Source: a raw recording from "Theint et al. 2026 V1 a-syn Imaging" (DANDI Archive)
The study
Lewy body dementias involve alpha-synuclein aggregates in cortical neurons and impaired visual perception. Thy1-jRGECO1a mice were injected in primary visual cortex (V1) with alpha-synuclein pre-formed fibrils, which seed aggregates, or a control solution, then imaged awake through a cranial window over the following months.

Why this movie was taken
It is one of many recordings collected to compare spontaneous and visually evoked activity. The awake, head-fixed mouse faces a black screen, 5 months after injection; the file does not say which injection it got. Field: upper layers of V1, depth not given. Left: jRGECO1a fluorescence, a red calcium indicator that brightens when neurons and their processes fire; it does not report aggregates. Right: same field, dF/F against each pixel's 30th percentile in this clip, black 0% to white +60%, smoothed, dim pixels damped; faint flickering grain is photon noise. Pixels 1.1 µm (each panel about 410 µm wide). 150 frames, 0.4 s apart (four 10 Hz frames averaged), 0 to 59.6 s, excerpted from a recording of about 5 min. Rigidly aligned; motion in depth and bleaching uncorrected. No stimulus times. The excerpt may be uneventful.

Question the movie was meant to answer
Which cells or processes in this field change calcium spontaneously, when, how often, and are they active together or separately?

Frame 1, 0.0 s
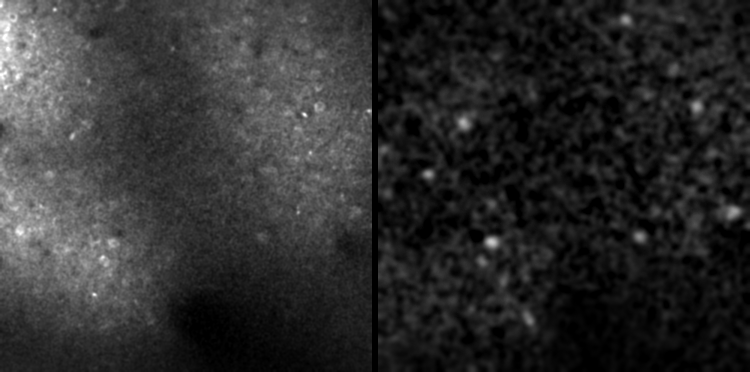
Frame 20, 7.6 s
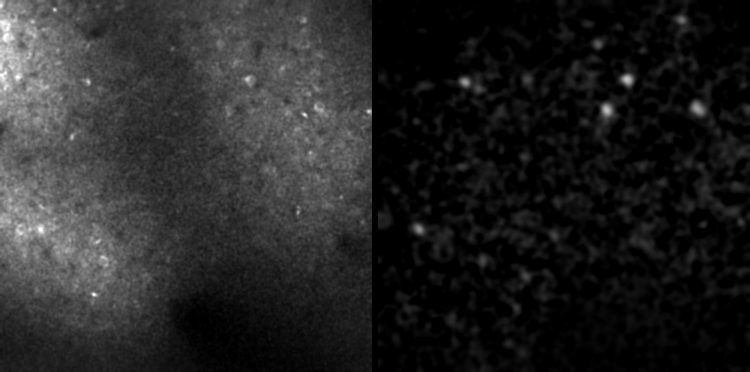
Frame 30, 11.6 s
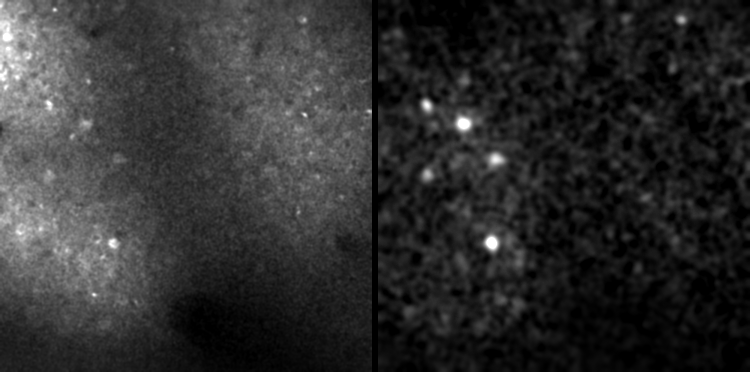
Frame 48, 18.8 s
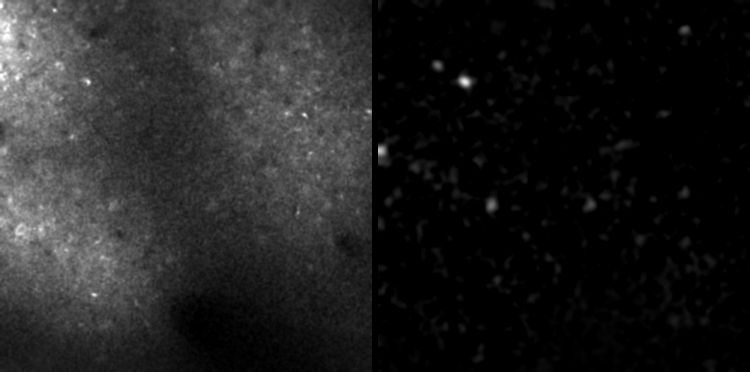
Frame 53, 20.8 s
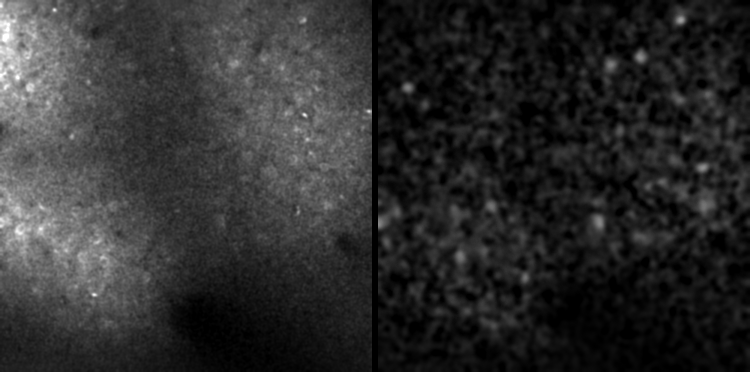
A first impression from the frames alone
The first frame and the 11.6-15.2 s episode show largely the same set of cells, so the clip may start in the same displaced focal plane or contain a recurring ensemble. Seen in the contact sheets: at least three of the eight spots at 0.0 s (one upper-left, one mid-left, one lower-left) lie where three of the five 11.6 s spots lie. All three are present again at 13.6 s, with a right-margin cell that also matches 0.0 s. At 15.2 s two of them persist and a spot right of the central band matches another 0.0 s spot. The notes treated the 0.0 s set and the 11.6 s set as unrelated. The lower-left member is the cell about 18-20 µm from the lower-left ring. The ring is the one usually visible (for example 23.6, 30.4, 38.8, 59.6 s), while its neighbour appears at 0.0, 11.6, 13.6 and roughly 51.2 s, so the two seem to replace each other. Inference: this favours an exchange of focal plane, with an unrecognised displacement at clip start that ended by about 2.4 s. The alternative is a real ensemble reactivated after about 12 s, perhaps whenever the animal moves. A 30th-percentile baseline taken mostly in the usual plane would make any cell found only in the other plane look active.

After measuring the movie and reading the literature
Movement brings the same cells back into view
Five of the seven cell-like spots lit at the start of the clip light up again about 12 seconds later, at moments when the imaged tissue itself has probably shifted, so this one repeat should not be counted as a recurring cell ensemble.

What cannot be tested comes first: this file has no depth measurement, no record of the animal's behaviour and no seconds before the clip. That the tissue moved in depth, and that the mouse moved, are inferences.

The recurrence itself is real. Five of seven sites lit at 0.0 s are lit again at 11.2-14.8 s, within two or three pixels, and no other well-populated frame (0 of 38) overlaps the episode as much. The lower-left cell and the ring 18 µm away do tend to replace each other: the ring is below its median in 28 of 28 displaced frames, and the cell exceeds 15% dF/F in 16 frames, all of them displaced.

Displacement is the better account. With active pixels removed, the remaining texture at 0-1.2 s resembles that at 12-14.4 s (r 0.17). When every window is allowed into the comparison, 5 of 131 match as well, all at 15.2 or 51.2-52.4 s, other displaced moments; on frames without my registration none of 131 does (r 0.19). The match has gone by 3.2 s. Contrast falls as well as rises, and more sites rise (15 of 121) or fall (3 of 121) with the displacement index than shifted controls give.

Several measurements go against a simple version. Absolute dimming far from active cells was not seen at the start, though that test barely saw the obvious 51 s event. Sideways shift is consistent in sign but also present at 8.4-9.6 s, when texture does not match. The start does not resemble the 51.2 s state better than ordinary windows do, and most of these cells are dark then. Two other start sites follow the index loosely (7 of 13 and 6 of 11 active frames). The lower-left cell drops from 104% to 1% at 13.2 s while tissue is still displaced, so real calcium transients probably contribute. Co-activation of six chosen cells disappears in 106 usual-state frames (r 0.036) but only partly with state-specific baselines (0.54 to 0.32). That neither proves nor excludes cells driven by movement.

The display can exaggerate the effect, since the 30th-percentile baseline comes mostly from the usual plane; frame averaging and alignment do not explain it. The cell set could be tested in none of the five other movies; brief texture changes occur in two. The source paper could not be opened. Depth motion mimicking activity in awake V1 is already published (PMC7318612). What remains is a caution for this clip: do not count co-active cells at 0-3, 11.6-18 and 51-55 s without depth correction.

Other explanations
1. Recurring ensemble without displacement (about 10%). For: six chosen sites, mean pair r 0.54, still 0.32 after state-specific baselines, 0.25 without onset frames, and 0.096 within the broadly defined usual state after its baseline (p 0.003). Against: with a stricter exclusion, 106 usual-state frames give r 0.036, p 0.09; sites were picked for being bright in these frames; the displacement index varies within states; all 121 sites show no excess co-activity (p 0.13). One repeat (two episodes) cannot establish an ensemble.
2. Movement or arousal that both shifts tissue and excites cells (about 50-60%, as an addition to the explanation). For: independent transients within displaced frames. Against a coherent group: within 11.2-15.2 s pair r runs from -0.63 to +0.83. Test needed: running or face video; not in the file.
3. Dim unmasked activity or neuropil making the texture match (about 12%). For: far from active cells (21% of area), dimming at the start is -0.11 v control 0.05 +/- 0.29, 34 of 103 control windows at least as dim, brightening 0.67 v 0.06 +/- 0.28. That test was weak: the 51.2 s change was only about 2 sd. Against: two-sided contrast and ring dimming.
4. Projection, averaging or excerpting. dF/F baseline: 30th percentile of a clip mostly in the usual plane favours showing cells of the other plane, so it can create part of the effect. Averaging four 10 Hz frames can blur fast motion but not create matching positions 12 s apart. Rigid integer alignment or my interpolation: rejected by the unregistered rerun. Excerpting: frame 1 is raw frame 374, not the recording start, so no start-up transient, but the onset of the first episode is cut off. Noise or saturation alone: <3%.

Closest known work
Nearest, opened: PMC7318612 (Ryan et al. 2020). Same: axial shifts of several microns in awake mouse V1 mimic activity, and correction changes correlations with running. Differs: synaptic boutons, vessel reference channel, measured z; it says larger structures vary relatively little over a few microns, whereas here soma-sized spots and a ring exchange with z unmeasured. Nothing is left as new beyond a warning about particular seconds of this clip. Also opened: PMC8376248, real spontaneous ensembles in layer 2/3 V1 with multiplane imaging over far longer recordings, the rival reading; PMC8643497, fibril-seeded mice with raised whisking-associated pairwise correlation in S1, a measure that displacement could in principle affect (my inference, not tested there); PMC12121936, no match to depth-motion terms. Abstracts only: PMC5559509, PMC6305597.

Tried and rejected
Frame correlation and PCA: slow trend mixed with state, not decisive. Skew of difference maps: positive because active cells dominate. Absolute dimming far from cells: negative for the start, underpowered. Field-wide co-activation: variance 7.11 v 6.12, p 0.13. Same-field search in other recordings: none. One fixed alternative plane for all episodes: rejected, start v 51.2 s template r 0.057 is ordinary. My first window null, which omitted suspected displaced windows: replaced by all windows. In other clips, the largest far-apart window similarities of the residual texture are of similar or larger size (0.02-0.11 v 0.033 here), so recurrence of texture as such is not special to this clip.

